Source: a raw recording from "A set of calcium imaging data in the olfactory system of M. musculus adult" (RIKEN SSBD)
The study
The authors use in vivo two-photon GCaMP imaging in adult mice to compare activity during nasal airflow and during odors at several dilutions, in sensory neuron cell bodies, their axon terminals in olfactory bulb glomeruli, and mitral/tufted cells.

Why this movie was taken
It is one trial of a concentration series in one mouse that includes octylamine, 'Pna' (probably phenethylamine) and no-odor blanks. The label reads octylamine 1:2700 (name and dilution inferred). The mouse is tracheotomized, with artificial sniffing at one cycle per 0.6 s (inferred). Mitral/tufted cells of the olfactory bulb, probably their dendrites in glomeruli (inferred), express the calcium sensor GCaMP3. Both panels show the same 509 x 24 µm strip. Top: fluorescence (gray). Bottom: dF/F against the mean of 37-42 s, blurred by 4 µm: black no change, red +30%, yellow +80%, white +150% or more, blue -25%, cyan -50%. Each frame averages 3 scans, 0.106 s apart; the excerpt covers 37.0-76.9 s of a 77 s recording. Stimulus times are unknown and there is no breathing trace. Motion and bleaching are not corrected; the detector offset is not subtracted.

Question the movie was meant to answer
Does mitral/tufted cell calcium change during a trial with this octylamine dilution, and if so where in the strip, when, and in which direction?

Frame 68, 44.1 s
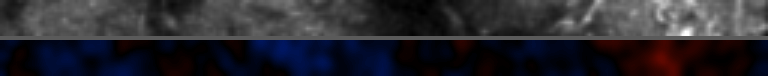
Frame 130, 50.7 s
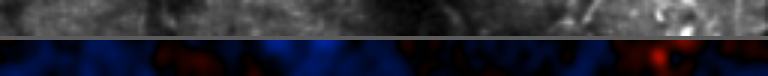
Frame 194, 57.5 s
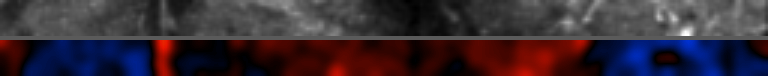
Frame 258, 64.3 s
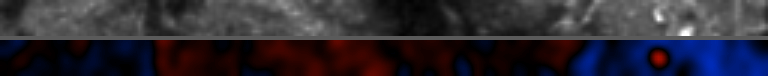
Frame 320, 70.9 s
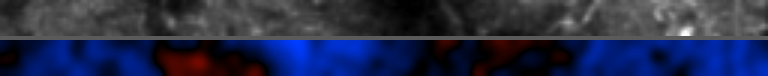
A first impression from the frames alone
An entire territory loses its sniff rhythm during the odor while its flanks are excited. Seen: the far-end neuropil falls almost uniformly to about 6-8% below baseline. It is sharply bounded by a raised patch at the extreme edge on one side and the lit thin process on the other, and it recovers when they fade. The notes measured its rhythm at about a quarter of its former size, with a smaller loss in the blank. Inference: lateral or presynaptic inhibition would fit, as would odor antagonism or suppression at the sensory neurons. The sharp edges argue for glomerulus-level gating rather than a diffuse baseline drift.

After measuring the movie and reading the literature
Octylamine quiets one glomerulus's sniff rhythm
In one mouse, a glomerulus-like patch of olfactory bulb dims and its beat with each artificial sniff shrinks to about a quarter to a third in 2 of 2 octylamine trials, far more than in the one blank and unlike 2 trials with another odor.

What cannot be tested comes first. There is no airflow record, no sensory-terminal imaging, no receptor block, one mouse and one blank. The observation stands; its cause does not follow from it.

Under artificial sniffing, many territories of mitral/tufted processes brighten with each puff of air. In octylamine 1:2700 the territory at the left end shrinks its 0.600 s rhythm to 0.26 [0.21-0.32] of its former size from about 56 to 62 s. All 9 odor-window cycles are below half the usual size, 30 of 32 tiles agree, and windows before the odor give 0.83-0.97. The mean reaches -7.6%, but drift had already reached -3.0%, so the net fall is 4.4 points. A small rhythm remains.

A neighbour, G3, keeps its rhythm at 0.97, so puffs continued. The signal falls further, to -11.7%, when all rhythm stops near 70.5 s, so this is not a detector floor. In-plane motion is negligible. Frame averaging and blur are constant, and the unnormalised grey panel gives the same ratio, 0.25.

The effect repeats at 1:900 (0.32; 2 of 2 octylamine trials). In 0 of 2 Pna trials does the mean fall, and the ratios there (0.73, 0.81) match the blank.

Several measurements count against a clean reading. The blank itself shows a weaker loss (0.74; mean -1.8), beyond its own null windows. A second territory, G5, is also suppressed by octylamine (0.52, 0.26) but falls even more in mean in the blank (-9.0; ratio 0.63), so a valve effect or residual odor contributes somewhere. Far-end texture changes during octylamine (correlation 0.957 and 0.922, versus 0.993), so uneven calcium change or a small focus shift is possible. Pna briefly excites this territory, which could hide inhibition.

The best explanation, inferred, is weaker sniff-driven excitation of this territory (about 45%). Lateral inhibition, possibly from outside the narrow strip, is close behind (about 33%): stronger visible flank excitation with Pna does not silence the territory, but unseen sources remain. The nearest opened paper, PMC8059884, found mitral/tufted suppression usually accompanied by reduced glutamate; PMC8578712 found it persists after GABA-B block.

What is left as new is narrow: a sniff rhythm reduced cycle by cycle in one territory while a neighbour keeps its own. The source text was unavailable, and the file name suggests that these trials belong to a published figure.

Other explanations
R1 Lateral inhibition from octylamine-excited glomeruli in or outside the strip (about 33%).
- For: it begins with flank excitation, and G5 is suppressed too.
- Against: visible flank excitation does not predict it (Pna); at 1:900 it outlasts the 62 s event (post/pre 0.55).
- A source outside the 24 um strip cannot be excluded.

R2 GABA-B presynaptic inhibition of sensory terminals (about 5%).
- Against: published suppressive responses persisted after GABA-B block (PMC8578712).

R3 Valve, airflow or residual-odor effect as the main cause (about 12%).
- For: the blank has far-end ratio 0.74 and G5 ratio 0.63 with mean -9.0. Judged by the blank, it could supply roughly a third of the amplitude loss (0.26 of 0.74) and 40% of the mean fall (1.8 of 4.4).
- Against: G3's rhythm is not reduced in the octylamine or blank trials; both octylamine ratios lie below the blank's.

R4 Motion, focus, bleaching, saturation or display (about 5%).
- For: far-end texture correlation drops to 0.957 and 0.922 with octylamine, so a small axial shift is not excluded.
- Against: it recovers to 0.987 at 1:2700; in-plane shift about 0.1 px; 0.02% saturated pixels; the grey panel agrees; 32 of 32 tiles fall while neighbours rise.

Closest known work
NEAREST: PMC8059884 (opened, passages), glutamate and calcium imaging in mitral/tufted tufts. Same: odor suppression of mitral/tufted calcium, nearly always with reduced glutamate, and little evidence for surround inhibition. Left as new: the cycle-by-cycle loss of a pre-odor sniff rhythm across one territory beside a neighbour that keeps its rhythm, in 2 of 2 octylamine trials. I saw no such measurement in the passages read.

PMC8578712 (opened): suppressed beside excited mitral/tufted glomeruli; persists after GABA-B block, eliminated by glutamate receptor block. Differs: no pre-odor rhythm amplitude in the parts read.

PMC6597857 (opened, passages): inhalation-linked suppression in single cells.

PMC11908152 (opened, passages): suppressed mitral/tufted glomeruli across concentrations, awake; no sniff-cycle analysis seen.

PMC7335155 (opened, passages): receptor-neuron antagonism in odor mixtures; mentions inhibitory responses.

PMC7378796 (opened, passages): sniff-locking of terminals and mitral/tufted cells; odor phase shifts.

PMC13116878 (opened, passages): airflow contributes to glomerulus-specific basal activity.

PMC3610170 (opened, passages): mitral/tufted imaging and sniffing; no matching result in the passages.

PMC10957668 (opened, no match).

PMC7443284 (tried, not open). Inagaki 2020 and Economo 2016 not opened.

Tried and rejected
- Weaker airflow everywhere: not the main cause, because G3 keeps its rhythm.
- Phase jitter or colour decoding: rejected by phase-blind and grey measures.
- Ordinary drift of amplitude: rejected at 1:2700 by null windows of 0.83-0.97.
- Bleed-through from G3: unlikely, since the phases differ by about 50 deg before the odor.
- Scaling with visible flank excitation: not supported by either Pna trial.
- 'An entire territory' as a unique event: rejected, since G5 does it too, also in the blank.
- 'Recovers when the flanks fade': partly. At 1:2700 recovery is abrupt near 62 s, after the thin process had already halved; at 1:900 it is incomplete.
- Correction: G3's Pna ratios in checks (near 1.0) are colour-clipped; the grey panel gives 2.5 and 1.9, so G3 is not a usable airflow control in the Pna trials.
- Registration of the 1:900 left half failed after 66 s when G2 brightened; those values were not used.
- Could processing have made it? Averaging 3 scans gives 5.7 frames per cycle in every window and the same 4 um blur applies throughout, so neither can create a change confined to 56-62 s. Colour-normalised dF/F is matched by the grey panel. The un-subtracted offset scales percentages, not odor/pre ratios. The excerpt starts at 37 s, so earlier spontaneous losses cannot be checked.

